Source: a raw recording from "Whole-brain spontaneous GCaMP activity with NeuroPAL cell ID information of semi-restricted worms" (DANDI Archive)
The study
The authors image nearly all head neurons of young adult C. elegans in 3D, with the worm semi-restricted in a microfluidic device, to record how spontaneous activity is distributed over identified neurons.

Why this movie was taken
It is one of many similar recordings, one worm each, and was not chosen for what it shows. This is animal 231013_02, NeuroPAL strain KDK92; no stimulus is given. Left panel: GCaMP in neuronal nuclei, brighter when calcium rises. Right panel: the same field in the red channel, TagRFP-T, a calcium-insensitive reference for where nuclei are and how they move. NeuroPAL colours, used to name cells, are in a separate image, so no neuron is labelled here. Spinning-disk confocal; each frame is a maximum projection of 25 planes 1.5 µm apart, each smoothed by 0.8 px, so nuclei at different depths can overlap. Pixels are 0.32 µm. The clip is an excerpt (raw frames 1148-1347 of 1646): 200 frames, about 0.6 s apart, 0 to 119.2 s. Contrast is fixed, set separately per panel, gamma 0.7. Motion and bleaching are not corrected; the view may be rotated or mirrored.

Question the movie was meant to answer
Without a stimulus, which head nuclei, if any, change in GCaMP brightness, when, and are the changes separable from movement seen in the red channel?

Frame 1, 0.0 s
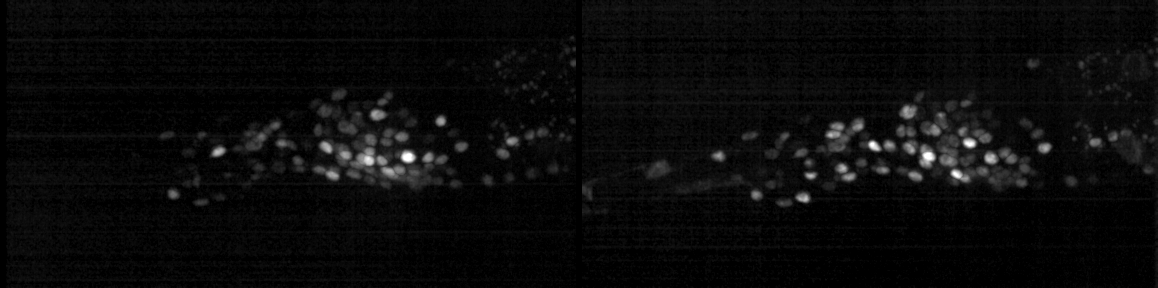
This is the head nervous system of a young adult *C. elegans*, where most of the animal's 302 neurons crowd into ganglia around the pharynx and send their processes into the nerve ring. Sensory neurons feed interneurons, which drive the command and motor neurons that set forward movement, reversal and turning. Most of these cells signal with graded potentials. Depolarisation opens voltage-gated calcium channels, and the calcium rise reaches the nucleus, where GCaMP reports it over seconds. TagRFP-T marks the same nuclei whatever their calcium, so a GCaMP change that TagRFP-T does not share points to activity rather than movement. With no stimulus, the recording asks which neurons change on their own.

The nose probably points away from the granular, likely autofluorescent gut seen in both channels. Sparse anterior nuclei lead back to the dense ganglia around the nerve ring, and a few nuclei trail posteriorly, perhaps in the retrovesicular ganglion. GCaMP levels are very uneven: one nucleus toward the rear of the dense cluster outshines all others, at the ceiling of the display, yet is clearly below the strongest nuclei in TagRFP-T, while several strong TagRFP-T nuclei are dim in GCaMP. That cell may have high calcium, but uneven expression could look the same, and one frame cannot separate them.

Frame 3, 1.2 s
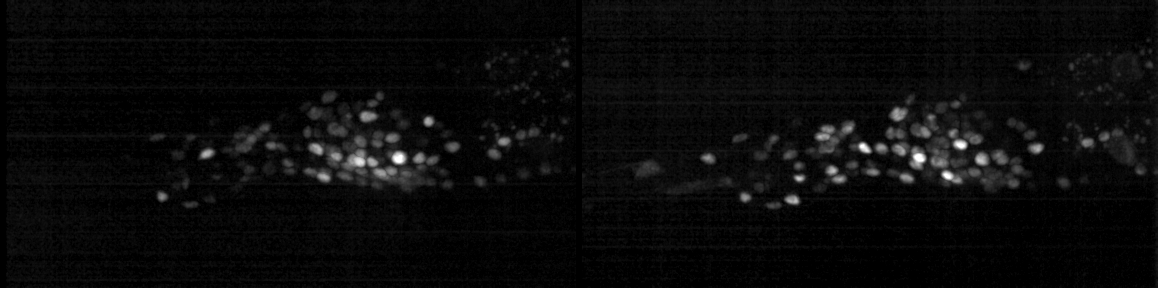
The worm's head slides a few micrometres noseward, while the pattern of calcium across its neurons stays essentially the same. GCaMP and TagRFP-T nuclei move together over both steps, so this is tissue displacement, with no sign of a wave of activity. The most anterior nuclei travel slightly farther than those behind the dense ganglia, so the head probably lengthens a little as it advances. Body-wall muscle could produce this as the semi-restricted worm pushes or relaxes within the channel, though passive drift is possible and no muscle is imaged.

The brightest GCaMP neuron and its bright neighbours keep their ranking, and small differences in other nuclei are no larger than movement through the focal planes could cause. Stable signal over 1.2 s does not show that the neurons are silent: nuclear calcium often changes over several seconds, and a sustained active state would also look steady.

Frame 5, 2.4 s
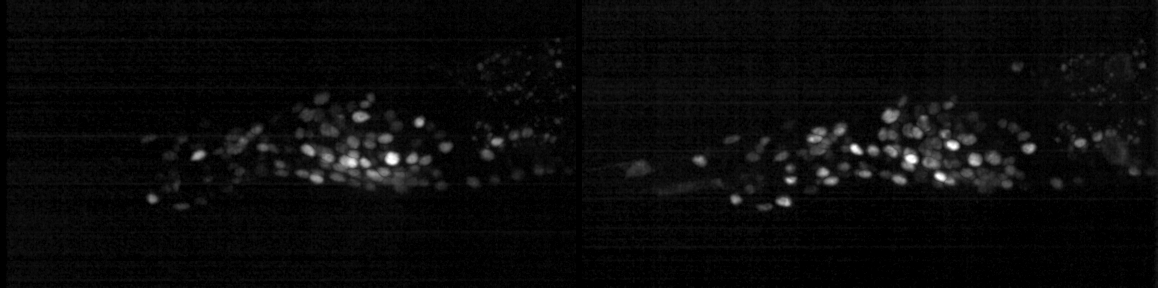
The head keeps sliding noseward and its neurons hold the same calcium pattern, so the worm is moving without any clear change in neural activity. The dense ganglia and the trailing posterior nuclei advance about 2 µm and the most anterior nuclei nearly 3 µm, with most of the travel in the second half of the interval. GCaMP and TagRFP-T nuclei move in step, and the gut shifts noseward too, so the whole front of the body is being carried forward while the head continues to lengthen slightly. A push by the body-wall muscle or the release of an earlier compression would both fit; steady drift alone would not explain the stretch.

The brightest GCaMP neuron and the bright row beside it keep their ranking, and no nucleus rises or falls convincingly against TagRFP-T. If motor circuits are driving this advance, their calcium was probably already at a steady level, or is changing too little to see over 1.2 s.

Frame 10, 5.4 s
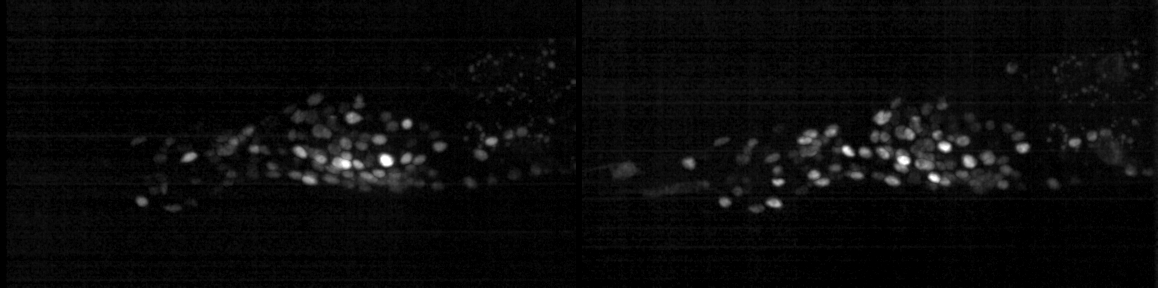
The worm's head keeps creeping noseward and stretching, but more slowly, while most of its neurons hold their calcium levels. The dense ganglia advance about 2.5 µm and the most anterior nuclei about 3.5 µm over these 3 s, less than half the speed of the previous interval. TagRFP-T and GCaMP nuclei shift together in small, fairly even steps. The stretch between nose and ganglia has now continued across several intervals, which fits a relaxing head or a sustained gentle push better than a brief muscle twitch, though the channel's own restraint could also set the pace.

The brightest GCaMP neuron stays at the display ceiling. The bright neuron just anterior to it gains about 15% with steady TagRFP-T, but nuclei overlap closely there and a small change in depth could do the same, so this is only a candidate to follow. No group of neurons switches state, so this slow movement is not accompanied by any obvious population-wide calcium change.

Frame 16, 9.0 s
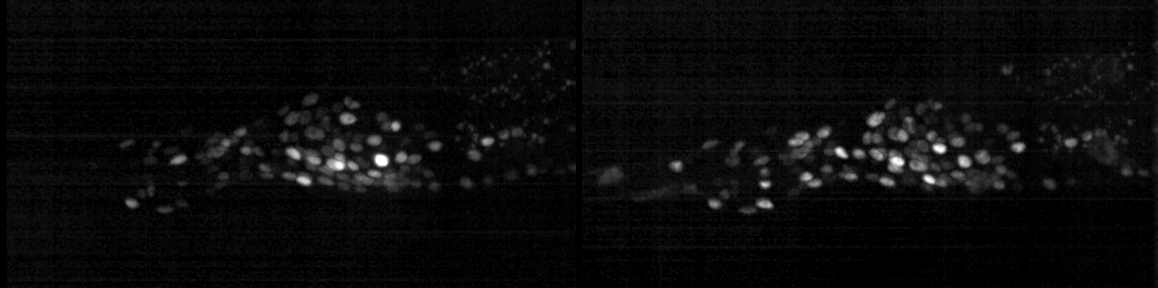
One neuron slowly raises its calcium while the head continues to stretch noseward. It lies at the edge of the ganglia on the side of the trailing posterior nuclei, and its GCaMP climbs by about a third with TagRFP-T nearly flat, so a slow change in drive is more likely than a focus shift. The neuron at the front of the bright row gains about 15%. One bright neuron in the anterior group dims by about 15% while its TagRFP-T stays level, so it is probably losing calcium. The brightest GCaMP neuron stays at the display ceiling, and its anterior neighbour no longer gains on it, which weakens the earlier candidate rise.

Over these 3.6 s the posterior nuclei move about 1.5 µm, the dense ganglia nearly 2 µm and the most anterior nuclei 3.5 to 4 µm, so the tissue is lengthening along its axis, not just being carried. TagRFP-T shows the advance is uneven: the nuclei creep until about 7.8 s, then take a larger step of around 1 µm by 8.4 s. That brief step fits a small muscle contraction or a slip against the channel wall on top of the slow extension, but the nuclei alone cannot tell which. The slow calcium changes run on through this step without a jump.

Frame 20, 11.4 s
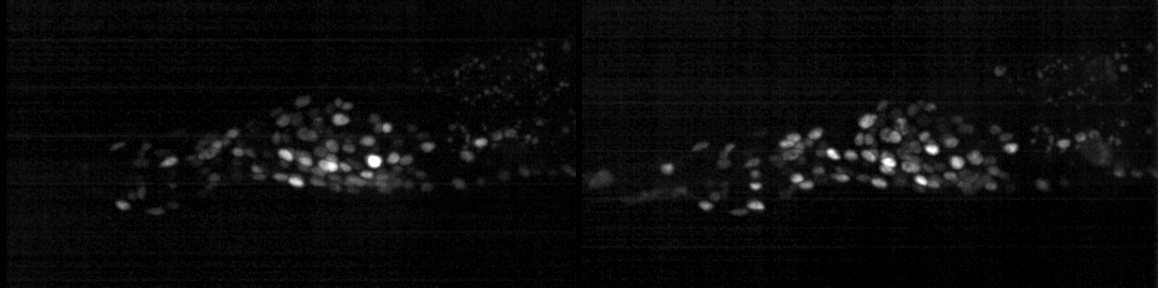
The worm's head is now carried noseward more as a unit, while its neurons change little and slowly. The gut, the trailing posterior nuclei and the dense ganglia all advance about 2 to 2.5 µm and the most anterior nuclei nearly 3 µm, so lengthening continues but contributes less than in the previous interval. In both channels the nuclei move little until 9.6 s, take their largest step (about 1 µm) by 10.2 s, then slow. This second short step, again spread along the tissue, probably reflects force from the body behind or a slip against the channel wall more than local stretching of the head. The anterior nuclei also shift slightly sideways, which could be a weak bend.

The brightest GCaMP neuron holds its level through the step, and its anterior neighbour stays steady. The ganglion-edge neuron keeps creeping up, by less than 10%, and the anterior neuron that was dimming barely falls further. No distinct calcium transient accompanies the advance.

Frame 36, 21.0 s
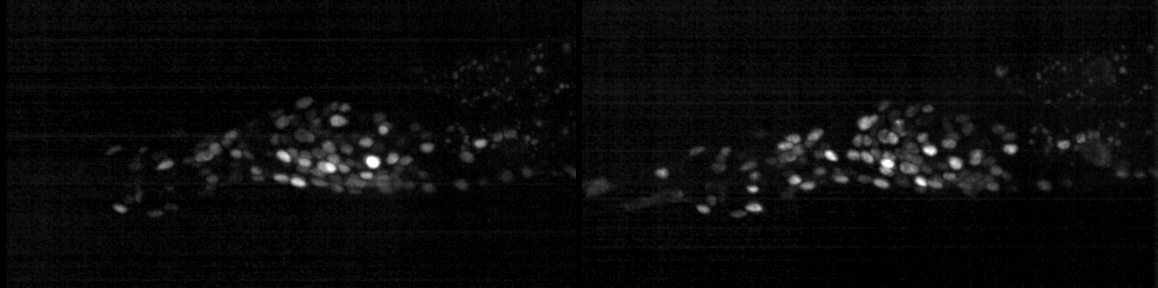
A second neuron at the ganglion edge slowly raises its calcium as the worm's advance nearly stops. It sits just anterior to the edge neuron that brightened earlier, and its GCaMP grows by about half over these 9.6 s while TagRFP-T stays nearly flat, so its calcium is probably rising. The first edge neuron now holds a plateau. These slow drifts continue in a nearly still head, so movement does not explain them. The brightest GCaMP neuron stays at the display ceiling, and its anterior neighbour is at most slightly dimmer.

The trailing posterior nuclei stay almost in place and the dense ganglia shift by less than 1 µm, while the most anterior nuclei move 1 to 1.5 µm noseward and about 1 µm sideways. The body behind has therefore stopped pushing the head along, but the head still lengthens a little, and the sideways component makes the weak bend suggested earlier more likely.

Between 19.2 and 21.0 s, TagRFP-T shows a nucleus in the dense ganglia slide about 1 µm toward its posterior neighbour while most bright nuclei hold still. Cells at different depths are probably shearing past each other, perhaps through slight rolling or a small pharyngeal movement.

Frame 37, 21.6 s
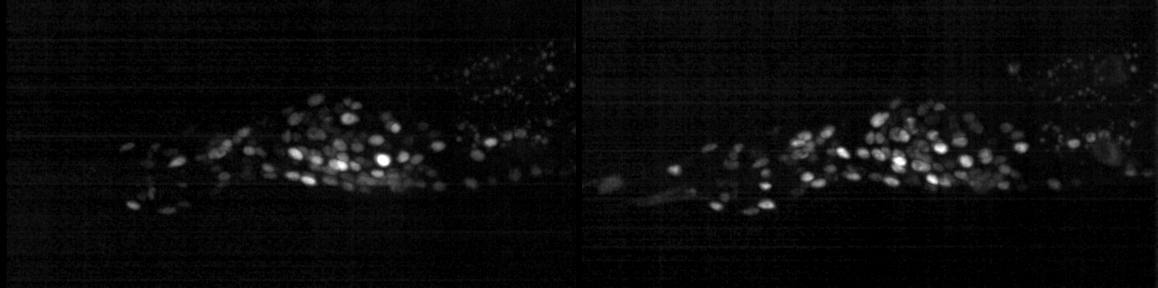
The worm abruptly pulls its head backward, reversing the slow noseward advance that had nearly stopped. The dense ganglia move about 3.5 µm toward the tail in a single 0.6 s step, the most anterior nuclei about 4 µm and the trailing nuclei just over 3 µm, so the head shortens slightly while the whole front of the body retreats. GCaMP and TagRFP-T nuclei travel together, and the gut moves with them. This is the fastest displacement noted so far, about 6 µm per second, which fits active contraction of body-wall muscle, perhaps the start of a reversal, though elastic recoil of the stretched head could contribute.

No neuron changes its calcium clearly within this one step: the brightest GCaMP neuron and its bright anterior neighbour keep their levels. In other recordings the reversal command neuron AVA shows calcium transients during backward movement [PMC8439659]. Slow nuclear GCaMP could report such a rise later, so the absence of a change here does not exclude one.

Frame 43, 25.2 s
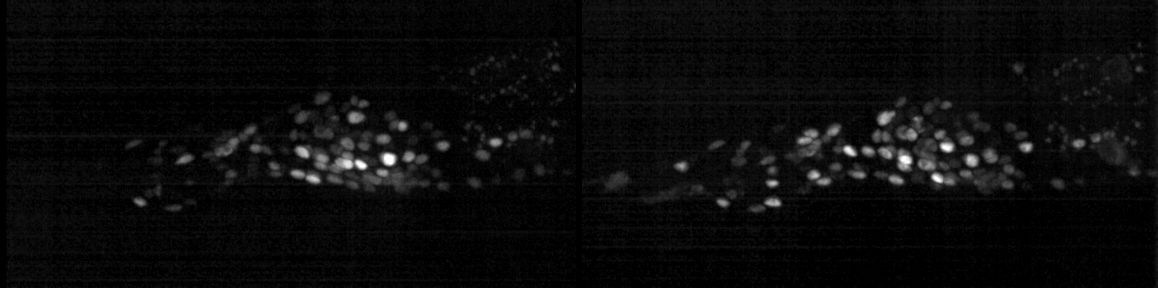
One neuron now raises its calcium quickly, the first fast transient of the recording. It lies in the dense ganglia between the brightest GCaMP neuron and that cell's bright anterior neighbour. It stays low until about 22.2 s, starts up at 22.8 s and climbs steadily to more than twice its starting level at 25.2 s, when it outshines the anterior neighbour. Nearby nuclei move together and TagRFP-T shows no comparable gain, so focus change is an unlikely cause.

Other neurons go the other way. The more posterior edge neuron, the neuron at the front of the bright row and the anterior neighbour each lose about 10 to 15% of their GCaMP while their TagRFP-T holds. In other restrained worms the reversal neuron AVA and the forward-associated RME motor neurons show opposed, long-lasting calcium changes [PMC13661047], and a similar exchange would fit here.

The worm meanwhile eases further tailward, the nuclei moving about 1.5 to 2 µm in small steps, much slower than the abrupt pull. The rise becomes visible about one second after that pull, which fits a reversal-associated neuron such as AVA, AVE or RIM seen through slow nuclear calcium, or feedback from the movement; without an identity this is a guess.

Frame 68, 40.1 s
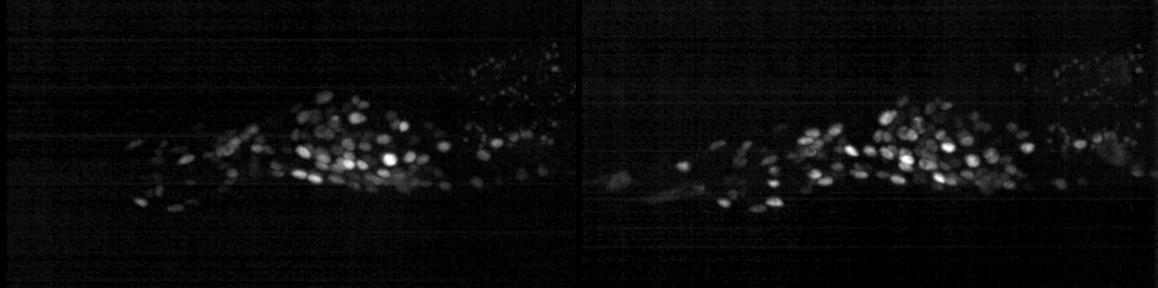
The neuron that switched on after the backward pull completes its calcium peak and turns off gradually, and the neurons that had dimmed recover as it does. It is strongest from about 26 to 30 s, at the display ceiling, then falls through 32.3 and 35.3 s until its bright anterior neighbour outshines it. By 40.1 s it is only moderately bright, so a rise of a few seconds is followed by a decay of about ten. The edge neuron and the neuron at the front of the bright row reach a low near 31 s and regain much of their GCaMP by 40 s, with steady TagRFP-T. This mirror image suggests opposing circuits or mutual inhibition, though it rests on one cycle. The more anterior edge neuron keeps brightening throughout, so not all cells follow either pattern.

The head is not entirely still. Ganglia, trailing nuclei and gut slip about 1.4 µm tailward together between 32.3 and 34.7 s, then creep back by nearly 1 µm. The active neuron simply goes on falling through this small slip, so passive-looking backward displacement alone does not excite it. The calcium outlasts the abrupt retreat, as expected if its drive ended with the movement while pumps and slow nuclear exchange prolonged the signal; a single pairing cannot establish that link.

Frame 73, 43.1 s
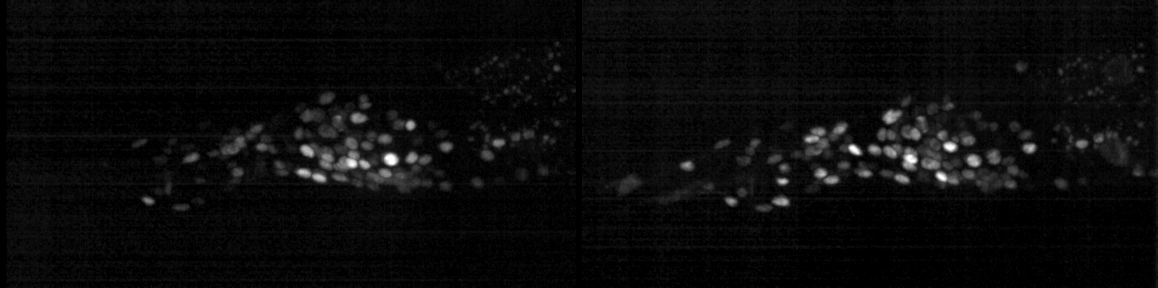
The worm's head begins to shorten again after a still spell, and one neuron's calcium may be starting to lift with it. TagRFP-T nuclei hold almost still until 41.9 s. Then, in two quickening steps to 43.1 s, the most anterior nuclei move about 2 µm tailward, the dense ganglia about 1 µm and the trailing nuclei rather less. Unlike the abrupt pull at 21.6 s, which carried the whole front of the body, this movement is concentrated toward the nose. Local contraction of head muscle is therefore more likely than traction from the body behind, although recoil of the stretched head would look similar.

A dim neuron at the anterior edge of the ganglia, flat until now, brightens slightly in GCaMP by 43.1 s with steady TagRFP-T. The neuron that fired after the earlier pull has stopped falling and edges up. Both changes are small and could still be noise, but they begin as the head starts to shorten. The brightest neuron stays at the display ceiling.

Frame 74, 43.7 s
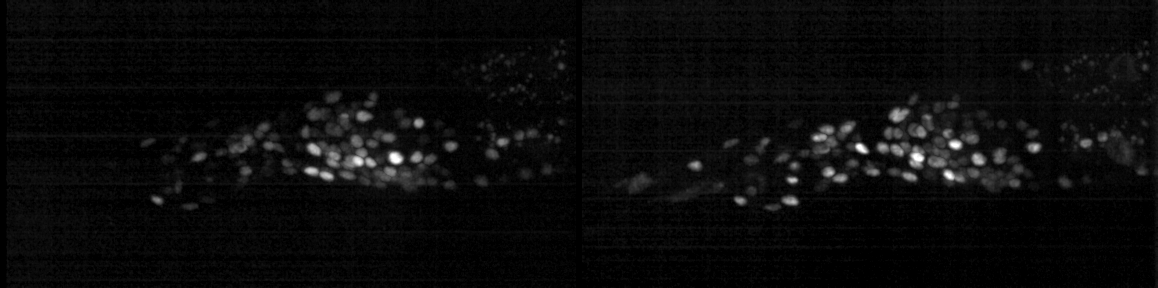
The worm's retraction now spreads from the head through the tissue behind it. In this single 0.6 s step, the most anterior nuclei move about 2.5 to 3 µm tailward, the dense ganglia about 2 µm and the trailing posterior nuclei about 1.3 µm, in both GCaMP and TagRFP-T. The head is still shortening, but most of the motion is now shared. A local head contraction is therefore no longer enough on its own: body-wall muscle may be pulling the front back, perhaps as a reversal begins, although recoil could still contribute.

TagRFP-T also shows one nucleus in the dense ganglia moving slightly farther than its bright neighbours and closing on the nucleus behind it, so cells at different depths probably shear as the head compresses.

The brightest GCaMP neuron stays high, and the neuron that fired after the 21.6 s pull shows no distinguishable renewed rise in this step. The anterior-edge neuron gains a little more, which makes its slight lift more credible, but one step is too short to judge.

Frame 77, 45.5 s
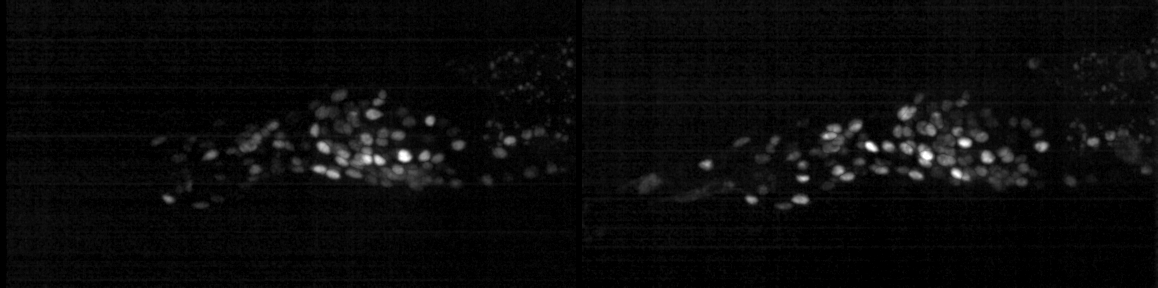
Several neurons begin to raise their calcium while the worm is still retracting. The neuron at the anterior edge of the ganglia gains about 80% in GCaMP over these 1.8 s and now stands out from its surroundings. The neuron that fired after the first pull gains about a quarter and separates from its anterior neighbour. A nucleus at the lateral edge, on the side away from the trailing nuclei, and one in the middle of the ganglia lift more weakly. TagRFP-T does not gain in these nuclei, so calcium is the likely cause. The rises start almost with the movement. That fits a motor command or rapid feedback from it, and frames 0.6 s apart cannot order the two, since nuclear calcium lags the membrane potential.

The retraction is losing speed as the head shortens further. The most anterior nuclei move nearly 3.5 µm tailward, the dense ganglia about 2.7 µm and the trailing posterior nuclei about 2 µm, in both channels. Roughly half of the travel comes in the first 0.6 s, followed by smaller, even steps. A quick pull followed by creep also occurred after 21.6 s. It would fit a brief body-wall muscle contraction followed by viscoelastic settling against the channel, although muscle held at weaker tension would look similar. The brightest GCaMP neuron stays high.

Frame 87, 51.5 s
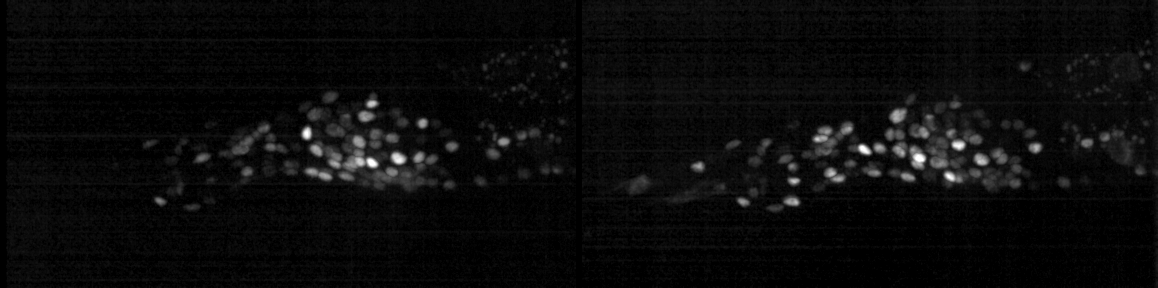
The ganglia switch calcium state as the worm stops retracting and creeps noseward again: one set of neurons climbs while another falls. The anterior-edge neuron more than doubles its GCaMP again and reaches roughly seven times its resting level. The neuron that fired after the first pull climbs to the display ceiling by about 49 s. The lateral-edge neuron more than doubles, and the mid-ganglia neuron gains nearly half. Over the same seconds the brightest GCaMP neuron leaves the ceiling for the first time, and its anterior neighbour, the neuron at the front of the bright row and both edge neurons lose about 15 to 20%. TagRFP-T changes much less, so most of this is calcium.

Opposed groups changing together suggest shared input and mutual inhibition. In other restrained worms, AVA and RME show opposed, long-lasting activity linked to backward and forward movement [PMC13661047]; these cells may belong to such groups, but none is identified.

The head, ganglia and gut advance together by 2 to 2.5 µm, mostly after 47.3 s, which fits a relaxing contraction or a gentle push. The rising neurons had started up during the retraction and go on climbing after it ends, so their calcium does not simply follow the direction of movement.

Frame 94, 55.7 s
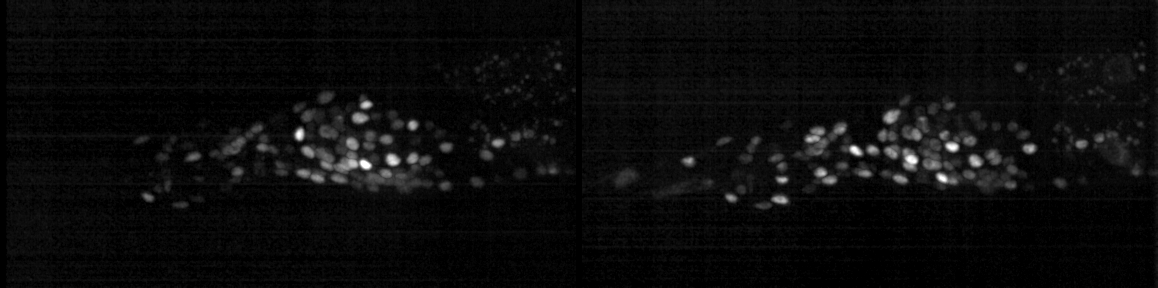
The neurons that switched on with the second retraction hold their calcium high while the worm's head starts another noseward extension. The neuron that also fired after the first pull stays at its peak and now outshines the previously brightest GCaMP neuron, which is itself fading. The neuron at the anterior edge of the ganglia remains bright, without a clear further rise, and the lateral neuron stays bright too. TagRFP-T shows no matching gains, so these cells probably remain depolarised or are clearing calcium slowly.

The nuclei shift little until 53.9 s, then accelerate to the largest step by 55.7 s. The most anterior nuclei advance 3 µm or more, the ganglia just over 2 µm and the trailing nuclei about 1.7 µm, so the head lengthens as it is carried forward. Relaxing muscle or a new push could do this. Calcium was already high before the acceleration, so movement at this moment did not trigger it; a role in ending the retraction remains a guess.

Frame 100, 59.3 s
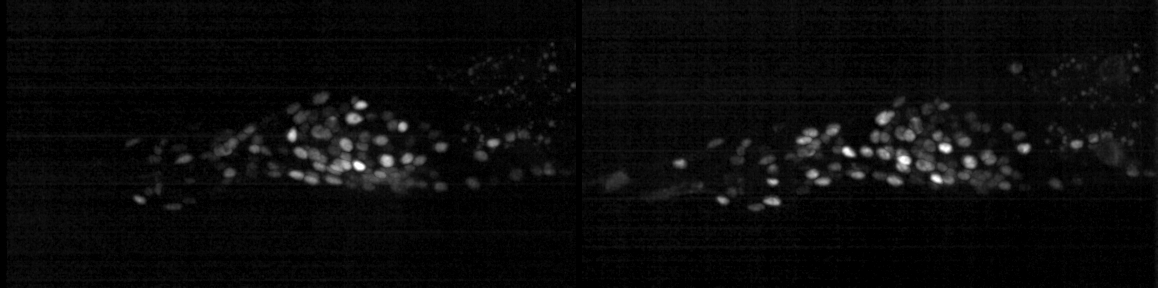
The neurons that switched on with the second retraction stay active as the worm's noseward advance slows, and one has just begun to decline. The neuron at the anterior edge of the ganglia loses roughly a sixth of its GCaMP by 59.3 s but is still about five times its resting level, with TagRFP-T steady. The lateral neuron is near its own peak at 57 to 58 s. The neuron that also fired after the first pull remains the brightest GCaMP nucleus, at the display ceiling. The cells thus rose together and have not yet parted far; small differences in timing could come from different sustaining currents or calcium clearance, though this is a guess.

The formerly brightest neuron, its anterior neighbour and the neuron at the front of the bright row keep dimming, far more than TagRFP-T does, so the opposing group is still losing calcium.

Ganglia and anterior nuclei move about 2 to 3 µm noseward in both channels, about half of it by 56.9 s. Most of the active cells stay bright through this movement, so the advance does not silence them.

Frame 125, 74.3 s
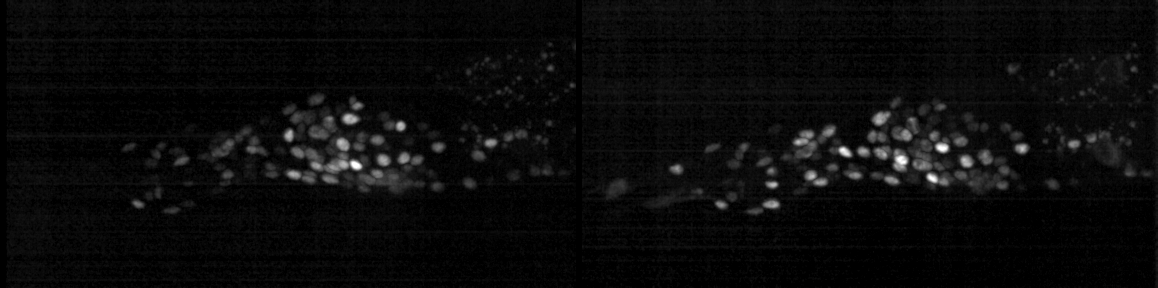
Calcium in the ganglia separates into cells that keep going and cells that decay, long after the second retraction. The neuron that fired after both retractions remains the brightest GCaMP nucleus, at or near the display ceiling, to 74.3 s. It had already been fading within about ten seconds of its first peak, so its longer plateau suggests continued drive rather than slow clearance alone. The lateral-edge neuron loses half its GCaMP and the anterior-edge neuron about a quarter, both without a comparable TagRFP-T loss. The mid-ganglia neuron dips, then rises again from about 70 s.

The formerly brightest neuron loses about a quarter and the neuron at the front of the bright row about a fifth, while their TagRFP-T falls only about 5%. Most other nuclei hold their GCaMP, so bleaching is not enough to explain these losses, and this group is probably still being switched off.

The head is almost still: the ganglia creep about 1 µm noseward over 15 s, while the most anterior nuclei also shift 1 to 1.5 µm sideways in both channels, a weak nose bend. Sustained calcium during this quiet spell shows that the persistent neuron does not need ongoing retraction, so it may report a lasting motor state, though that is a guess.

